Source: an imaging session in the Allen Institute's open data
# Drinking takes most of the movement signal out of the shallowest inhibitory cells of visual cortex

When this mouse shuffled on its wheel, nine in ten inhibitory neurons in its primary visual cortex became more active. When it shuffled just as fast while drinking, the cells nearest the brain's surface behaved almost as if it were sitting still. A quarter of a millimetre deeper, their neighbours went on reporting the movement. What looks like one signal shared by all inhibitory cells comes apart with depth once the animal is licking at the spout.

The same cells held two further surprises, both visible because the picture on the screen stayed put for a long time. Many were quieted by a new pattern and then grew steadily more active for 20 seconds as it aged. And many apparently kept signalling where its motionless bars lay, with no sign of fading. All of this comes from one hour in one mouse that was barely beginning to perform its task.

## The circuit and the experiment

Other work divides cortical inhibitory neurons into a few families. Parvalbumin (PV) cells inhibit the cell bodies of excitatory neurons, and somatostatin (SST) cells inhibit their dendrites. Cells containing vasoactive intestinal peptide (VIP) mainly inhibit SST cells, which inhibit them in return. Layer 1, just under the surface, has its own cells, some of which give long-lasting inhibition to the topmost dendrites (Abs et al., 2018, Neuron). The mixture shifts with depth: layer 1 and VIP cells dominate near the surface, while PV and SST cells become commoner below.

Here a four-month-old female mouse carried the calcium indicator jGCaMP8s in inhibitory neurons of all families. A two-photon microscope followed 741 of them in eight stacked planes, from 36 to 312 µm deep, about 11 times a second. That spans roughly layer 1 to the bottom of layer 2/3. "Shallow" below means the top two planes (172 cells) and "deep" the bottom two (190 cells). The families were not told apart, so every assignment of a response to a family is a guess. Activity is given as fluorescence above baseline (% ΔF/F), and differences in it as points.

The mouse was at an early stage of learning to detect change. A stationary grating stayed on the screen until it switched between vertical and horizontal, with no blank in between. A lick within a second of the switch earned water, and a premature lick postponed the switch. There were 254 changes, typically 10 s apart and sometimes more than a minute. The logged change times ran one second late, as both the water deliveries and the cells showed, and all times here allow for that. No pupil or eye measurements were available.

## 1. A shuffle recruits nearly every inhibitory cell

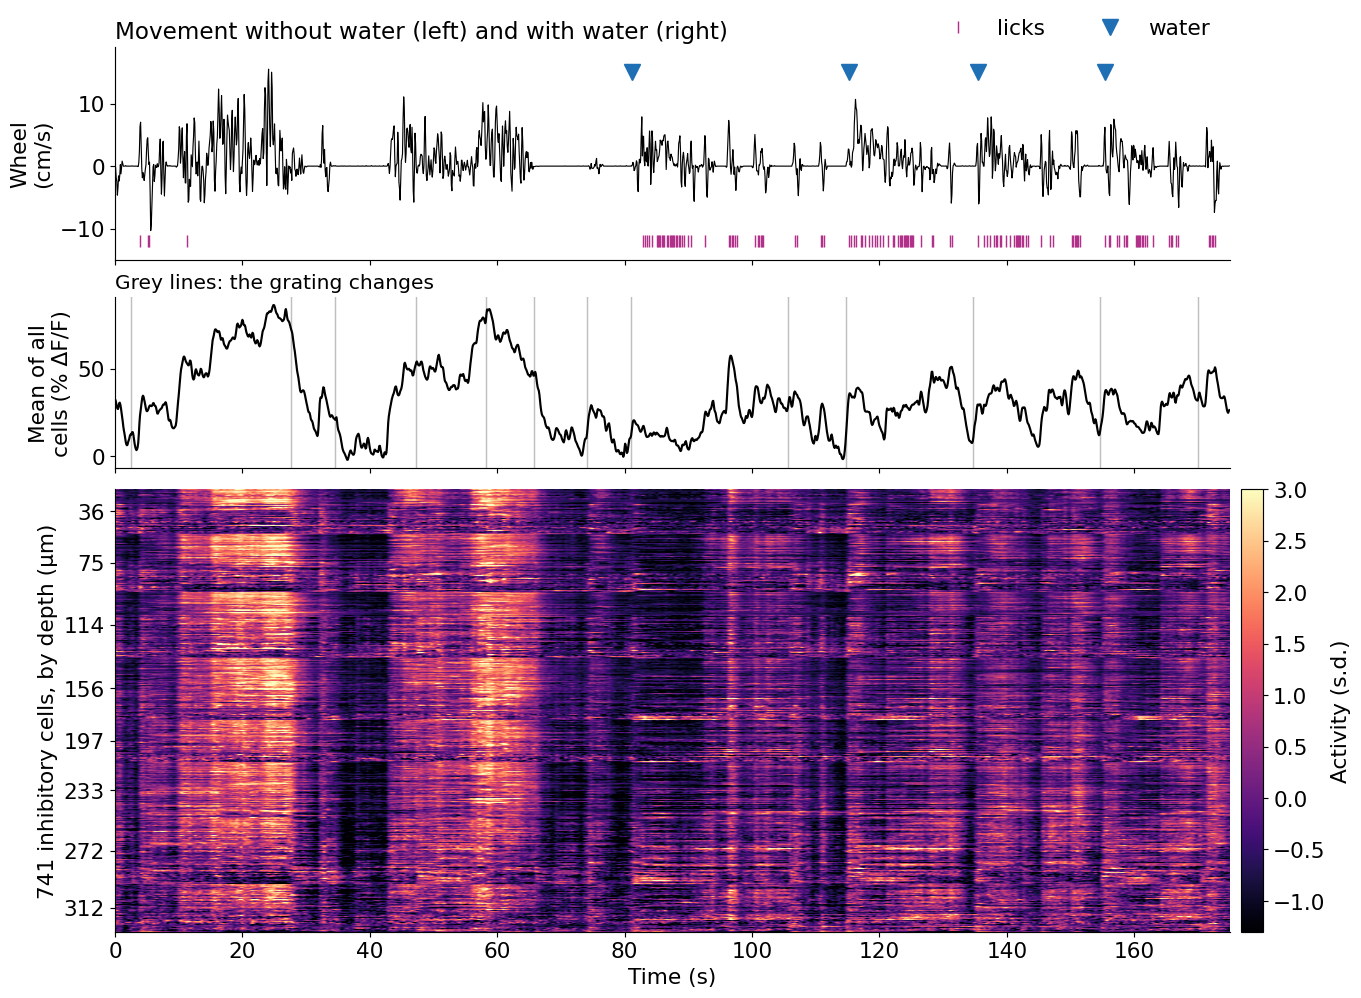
The figure shows three minutes of behaviour and activity. This mouse hardly ran. It rocked and shuffled for 58% of the session, at about 3 cm/s, and advanced only 34 m in the hour. Yet 688 cells (93%) were reliably more active during movement without licking than during stillness, and mean activity rose from 11% to 51% ΔF/F. Creeping at 1–2 cm/s already gave 43%, and pushing the wheel backwards gave 42%. The wheel alone predicted about half the variance of the population's mean activity in held-out stretches. In the typical cell it predicted 23% of the variance, against 8% for the gratings.

The cells began to rise about 0.3 s before the wheel got going, which argues against a mere jolt of the tissue. Their later course depended on depth. In 17 long bouts without licking, deep cells gained 26 points in the first second and rose no further. Shallow cells gained 25 points and kept climbing, to 41 points after about five seconds.

Only 22 cells (3%) were suppressed by movement, 12 of them shallow. They were consistent across both halves of the session, but only nine dimmed outright. The others fell only after the glow of surrounding fibres was subtracted, so even 3% may be too many.

Locomotion is known to raise the activity of VIP, SST and PV cells alike when a visual stimulus is present (Pakan et al., 2016, eLife). Inhibitory subtypes differ in how strongly they follow arousal, in step with the acetylcholine receptors they express (Bugeon et al., 2022, Nature). The early start and the weak dependence on speed suggest that these cells follow the state that accompanies movement more than the movement itself.

## 2. Drinking weakens that signal, most of all near the surface

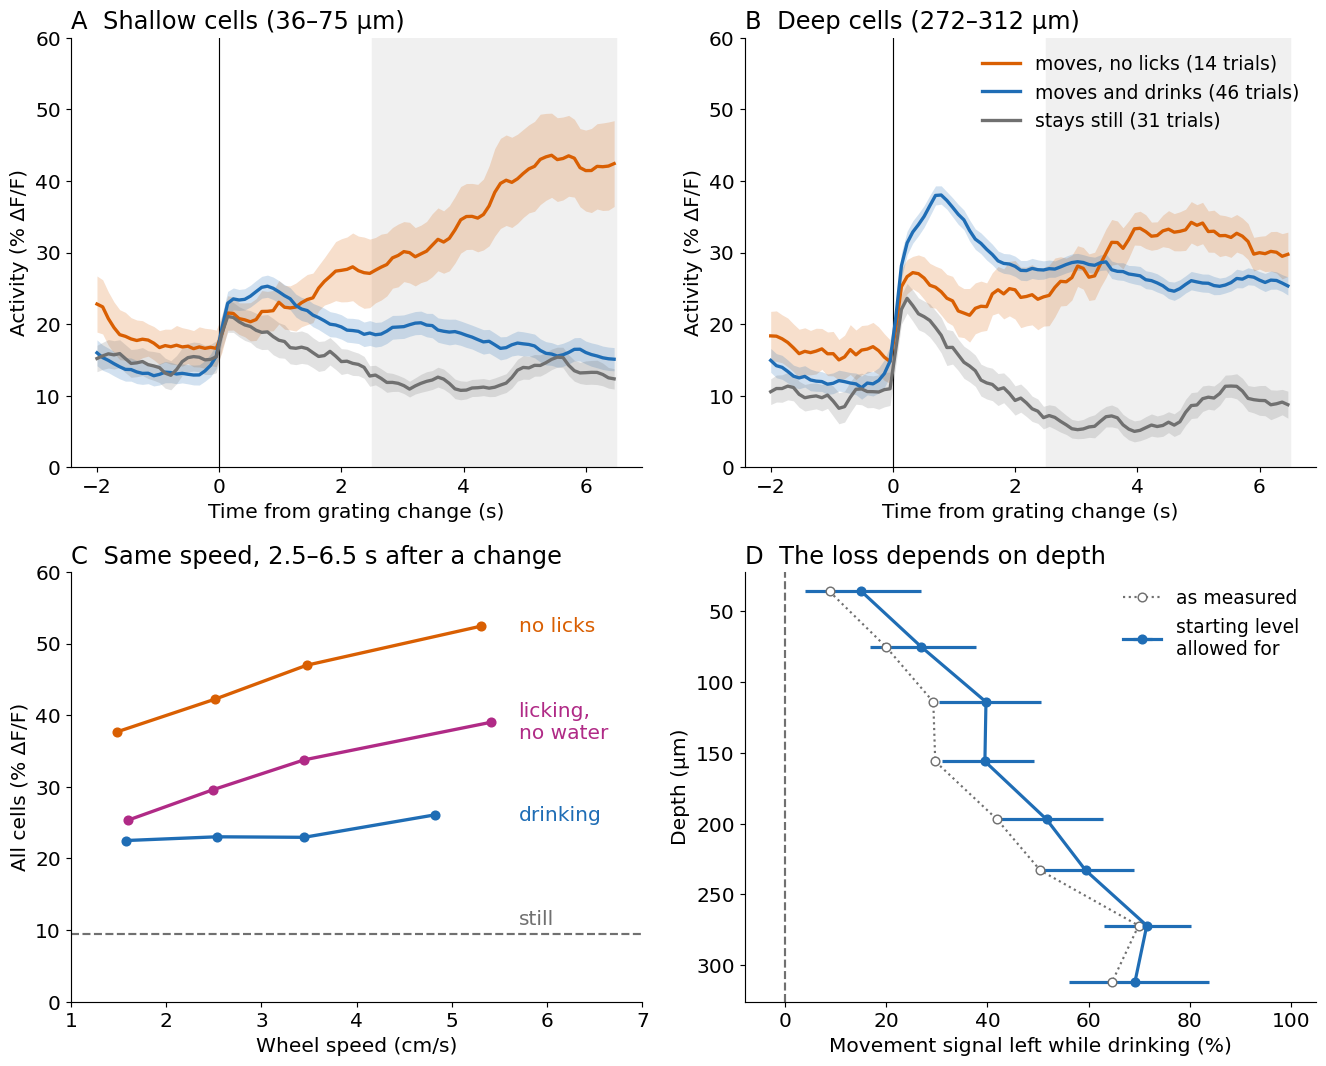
The mouse also shuffled while it drank. Between 2.5 and 6.5 s after a change, the wheel turned at 3.1 cm/s on 56 drinking trials and at 3.2 cm/s on 42 trials with movement but no licks. Mean activity was 24% ΔF/F in the first case and 46% in the second, against 10% when the mouse was still. With speed, earlier movement and time in the session allowed for, 542 cells (73%) were less active during drinking. Just 44 were more active, 31 of them deep, and only about half of the 44 were so before the surrounding glow was subtracted.

Rewards tended to come when the mouse had been quiet, so the drinking trials started lower, at 19% ΔF/F against 43%. Panels A and B therefore show only trials that began quietly. Shallow cells climbed to 37% if the mouse then moved without licking, but stayed near 18% if it moved and drank. Deep cells reached 31% and 27%.

The loss was graded by depth (panel D, with 95% intervals). With the starting level allowed for, cells at 36 µm kept only 15% of their movement signal. Cells at 156 µm kept 39%, and cells in the two deepest planes kept about 70%. The population's drop appeared in every third of the session and in uncorrected fluorescence. Activity was as low for free water as for earned water, so success at the task was not its cause.

Much of the drop needed no water at all. Licking a dry spout produced more than half of it (panel C). At 3–4 cm/s and the same time after a change, activity was 47% ΔF/F without licks, 34% with dry licks and 23% while drinking. Dry licking was also slower, and water added no reliable effect once lick rate and starting level were allowed for. The session therefore cannot separate the act of licking from the reward.

This is not what reward is best known for. Early in learning, reward rapidly activates most VIP cells across the cortex (Szadai et al., 2022, eLife). Shallow cells here did rise by about 10 points in the first second of rewarded trials, when the new grating, the water and the start of movement coincided. But the lasting effect was low activity.

My guess is that movement brings two inputs. A fast one reaches all depths with any movement. A slow one, perhaps acetylcholine acting on layer 1 and VIP cells, builds up during exploration and is withheld during licking. That would explain why the depths that keep climbing during a long bout are also those that lose most during drinking, although shallow cells must lose part of their fast rise too. A duller possibility is that the mouse's posture, eyelids or pupils change as it drinks.

## 3. A new grating excites briefly, then quiets more cells than it drives

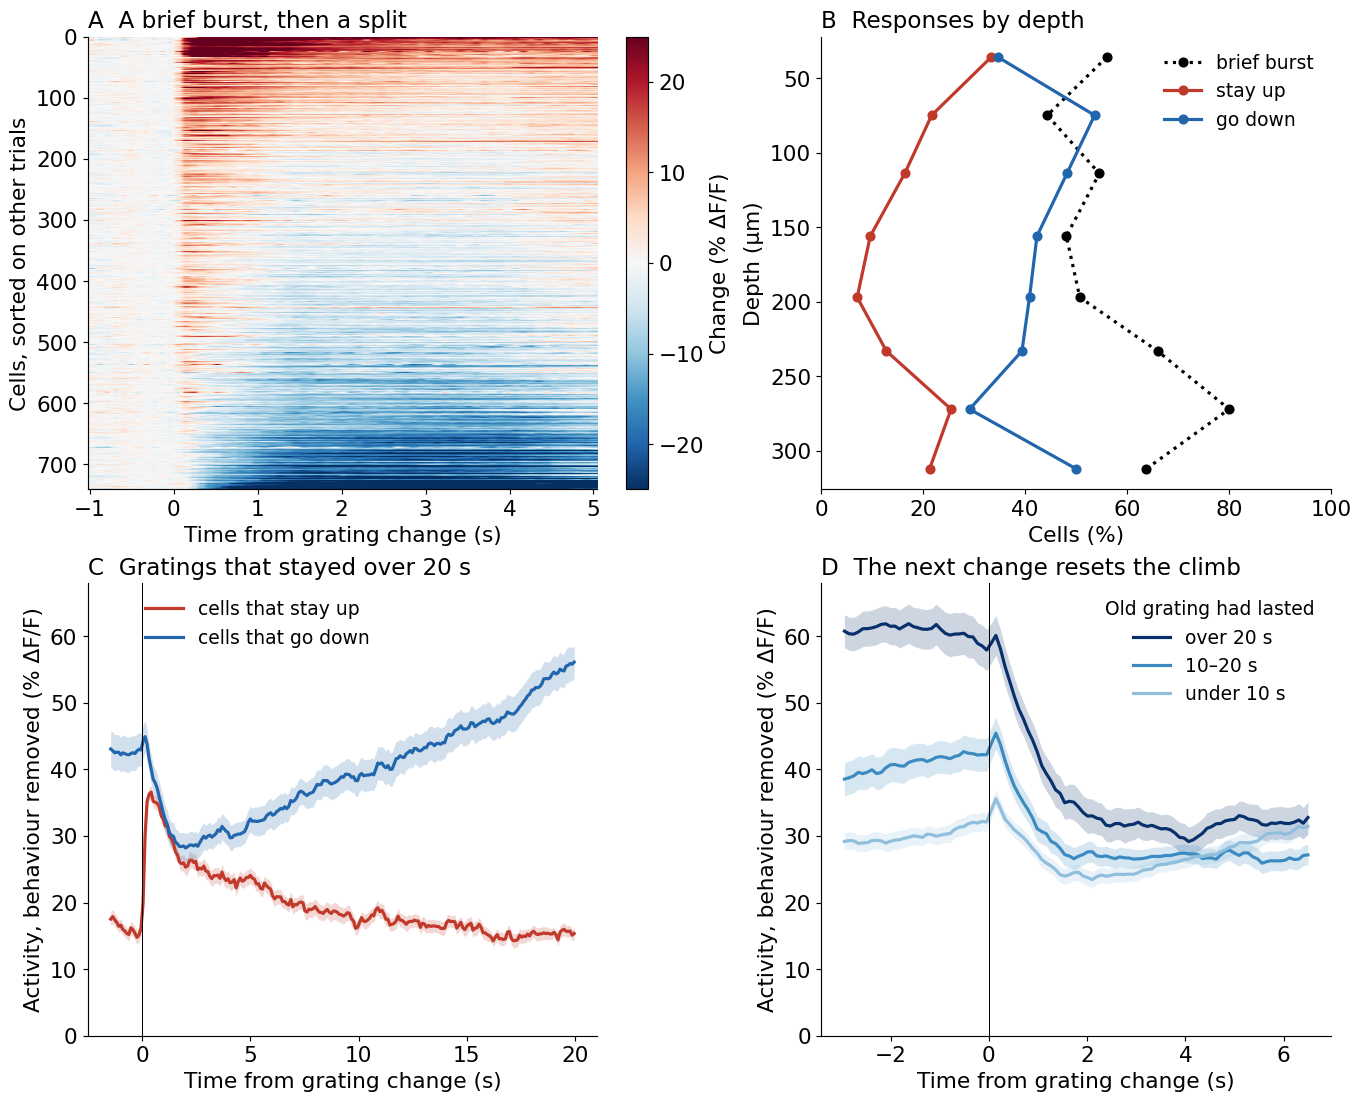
The 192 unrewarded changes show the visual response free of drinking. The population rose within about a tenth of a second, and 432 cells (58%) were excited in the first 0.4 s. This burst involved 73% of deep cells and 49% of shallow ones. It was twice as large at depth, 11 points against 5, perhaps because those cells lie closer to the input arriving from layer 4.

Then the population split (panel A). Between 1.5 and 3 s after the change, 136 cells (18%) stayed above the level they had held under the old grating, by 10 points on average. More than twice as many, 313 cells (42%), fell below it, by 12 points. The mouse had not simply stopped, since the wheel sped up slightly. Allowing for movement and licking raised the suppressed share to 57%, and all 313 cells also fell in uncorrected fluorescence.

Cells that stayed up formed two tiers (panel B). They made up 33% of cells at 36 µm, only 7% at 197 µm, and 25% at 272 µm. Suppressed cells occurred at every depth. They were the more strongly driven by movement, gaining a median of 48 points against 22 for the cells that stayed up.

In other work, VIP cells are strongly tied to locomotion and are suppressed by high-contrast gratings, while SST cells have the complementary preference (Millman et al., 2020, eLife). A plausible reading is that a fresh grating drives deep SST cells and a set of layer 1 cells, which then inhibit the rest. The suppressed group is probably too large to be VIP cells alone. Some members may simply lose excitation as the surrounding network is inhibited.

## 4. The quieted cells climb as the picture ages

On 49 occasions a grating stayed for more than 20 s. Cells identified as suppressed on other trials did more than settle back. They climbed from 28% ΔF/F at 2–6 s to 52% at 16–20 s, and they rose on 41 of the 49 occasions. Cells that a change excited sank from 25% to 16%, a fall that was clear only with the surrounding glow subtracted. Across all cells, the further a change pushed a cell down, the more it later climbed (correlation −0.86). Drop and climb are largely two halves of one cycle, since each drop starts from wherever the last climb ended.

Behaviour is a serious rival here, because a grating lasted long only when the mouse kept licking too early, and 29 of the 49 began with a reward. But with the estimated effects of movement, licking and reward removed, the suppressed cells still rose from 31% to 51% (panel C). They rose as much during the 20 long gratings that followed no reward, and they were also more active under older gratings when the mouse sat still.

The next change undid much of the climb within two seconds (panel D), whereas without a change the cells stayed high. Just before a change, suppressed cells were 28 points more active if the old grating had lasted over 20 s than if it had lasted under 10 s. Afterwards the gap was 9 points. Without the allowance for behaviour the reset was less complete, from 35 to 22 points, so some slow arousal probably rides on top.

The balance between the two groups thus reflects how long the scene has stayed the same. With drifting gratings lasting 10 s, SST cells mostly weaken while VIP and PV cells strengthen (Heintz et al., 2022, Nature Communications). The pattern here is similar, with a motionless image and over twice that time. The simplest guess is that the excited cells adapt and gradually release the others, although most of their fall was over by 10 s while the climb went on. VIP cells in trained mice also ramp up between familiar images and when an expected one is omitted (Garrett et al., 2020, eLife). In a mouse this unskilled, adaptation seems a likelier cause than anticipation.

## 5. Inhibitory cells keep reporting where the bars are

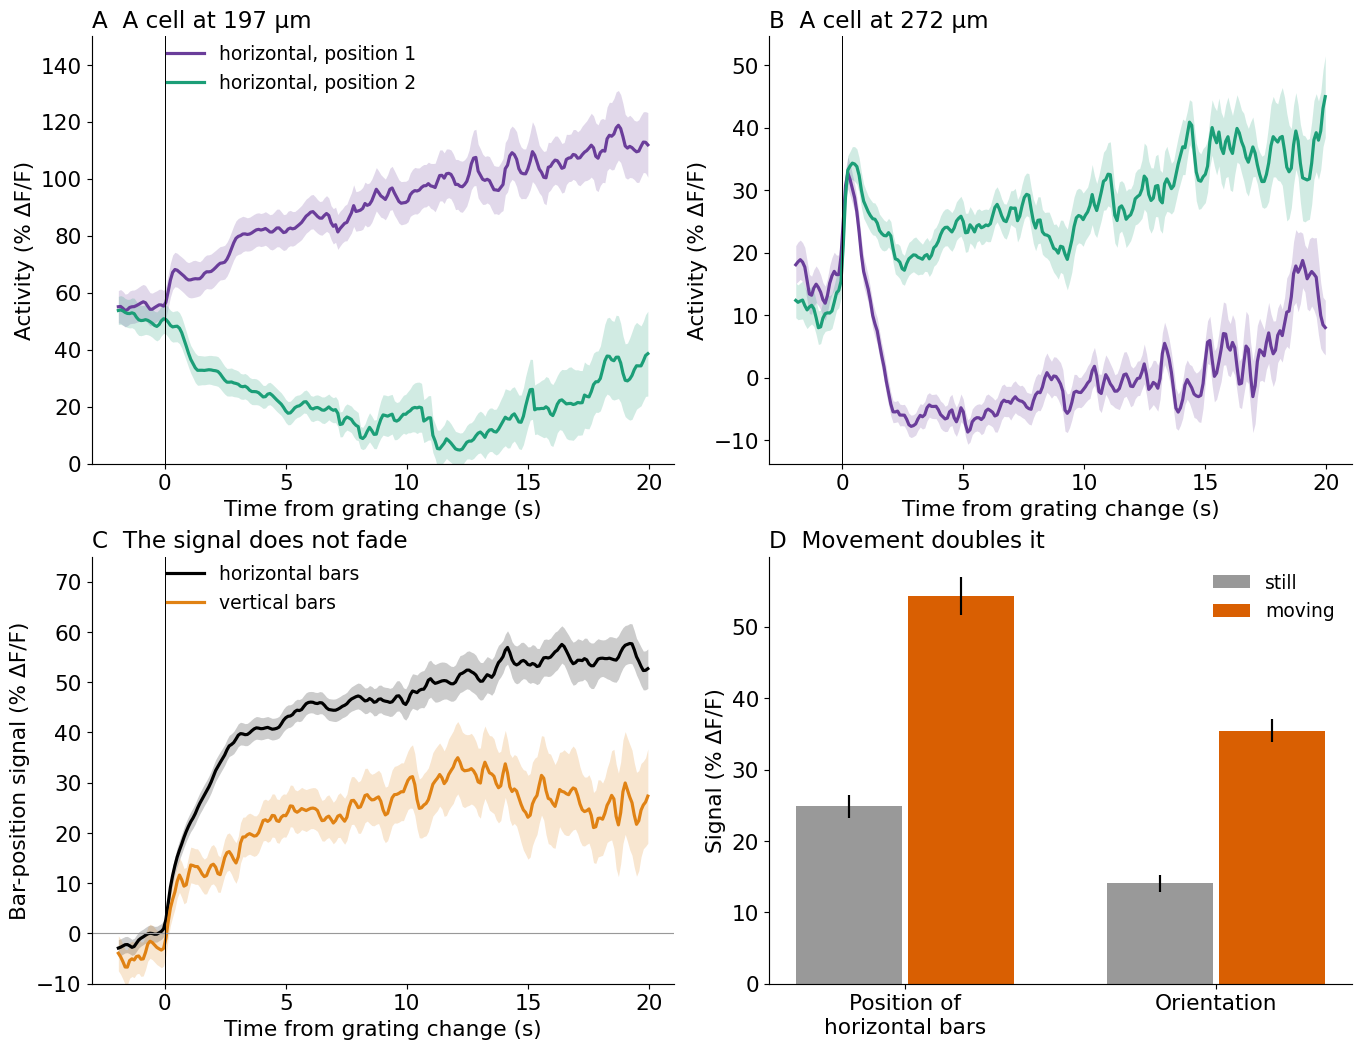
Each orientation came in two versions, rotated by 180°. For a stationary grating, that should change only where the light and dark bars fall. The images were not available, so this reading, and which pair is horizontal, rest on the usual convention for the task.

Inhibitory cells are often thought to pool so many neighbours that such detail averages out. Here 329 cells (44%) distinguished the two horizontal gratings between 2 and 6.5 s after onset. That is more than the 239 (32%) that distinguished horizontal from vertical. Panels A and B show two of the clearest cells, with opposite preferences. Preferences repeated between the halves of the session (correlation 0.74).

The signal did not fade. Panel C shows how far the two gratings drove the oppositely tuned groups apart, on trials not used to pick the cells. The separation was 38 points at 2–4 s and about 55 points at 15–20 s. The population identified which horizontal grating was showing on all 127 held-out trials at 2–4 s, and on 27 of 28 at 15–20 s. The slow initial rise may largely be calcium accumulating. The persistence is not, because the signal halved within a second once the grating was replaced.

The mouse's movements and licks did not reveal which version was showing. Cells with opposite preferences were intermingled, with only faint clustering, which argues against stray screen light. The probable source is sustained input reporting whether a cell's small patch of the visual field is light or dark. Mouse visual cortex is known to contain domains favouring light or dark (Tring et al., 2022, Nature Communications), so local pooling need not cancel this information.

The two vertical gratings were distinguished by only 116 cells (16%), and the population told them apart on 88% of trials. Head-fixed mice move their eyes mainly horizontally (Meyer et al., 2020, Current Biology). That would shift vertical bars across the retina while leaving horizontal bars in place. It is an attractive guess, but the bars may simply have fallen more favourably on this patch of cortex in one orientation.

## 6. Movement enlarges the visual signal

Movement did more than add a constant to every cell (panel D of the last figure). In a grating's first several seconds, the separation between the two horizontal gratings grew from 25 points in stillness to 54 during movement. The separation between orientations grew from 14 to 35 points. Cells largely kept their preferred bar position across the two states (correlation 0.74).

The doubling was not universal. Once a horizontal grating was more than 12 s old, the signal in stillness had partly caught up, at 44 points against 60. The weaker signal for vertical bars showed no clear gain during movement without licking.

Locomotion is known to raise the gain of excitatory cells in this area, and the inhibitory cells probably inherit that gain from them. Calcium indicators can exaggerate differences at higher activity, so the increase in spikes may be less than twofold.

## 7. The circuit registered changes that the mouse ignored

The mouse earned water on 43 of 235 changes (18%), and another 19 changes came with free water. Over the first 40 minutes it scored 16 hits, where its spontaneous licking would have produced about 18. In the last 20 minutes it scored 27 of 77, against about 17 expected (p = 0.004). That may be the start of learning or a return of interest. I chose the split after seeing the behaviour, and the session as a whole was not reliably above chance.

The inhibitory cells responded to changes throughout. In the first quarter of a second after unrewarded changes they rose by 5.6, 5.2 and 7.1 points in successive thirds of the session, a modest late gain that could reflect alertness as easily as learning. Within the first second, the population identified the new orientation on 99% of held-out trials, misses included.

The early response was larger on hits than on misses, 11 points against 6. But on over a third of hits the wheel was already turning as the grating changed, and the difference was not reliable once movement and the preceding state were allowed for. Before the change, activity was 17% ΔF/F on hits and 29% on misses, mostly because the mouse had been stiller.

The information needed for the task was therefore already present in this cortex. What the mouse lacked was probably the link from that information to a lick. If that link is learned in the seconds after a reward, it is learned while the shallowest inhibitory cells are unusually quiet for a moving animal. Whether their quiet opens the topmost dendrites to a teaching signal, or instead releases SST cells to inhibit those dendrites, depends on which families they belong to.

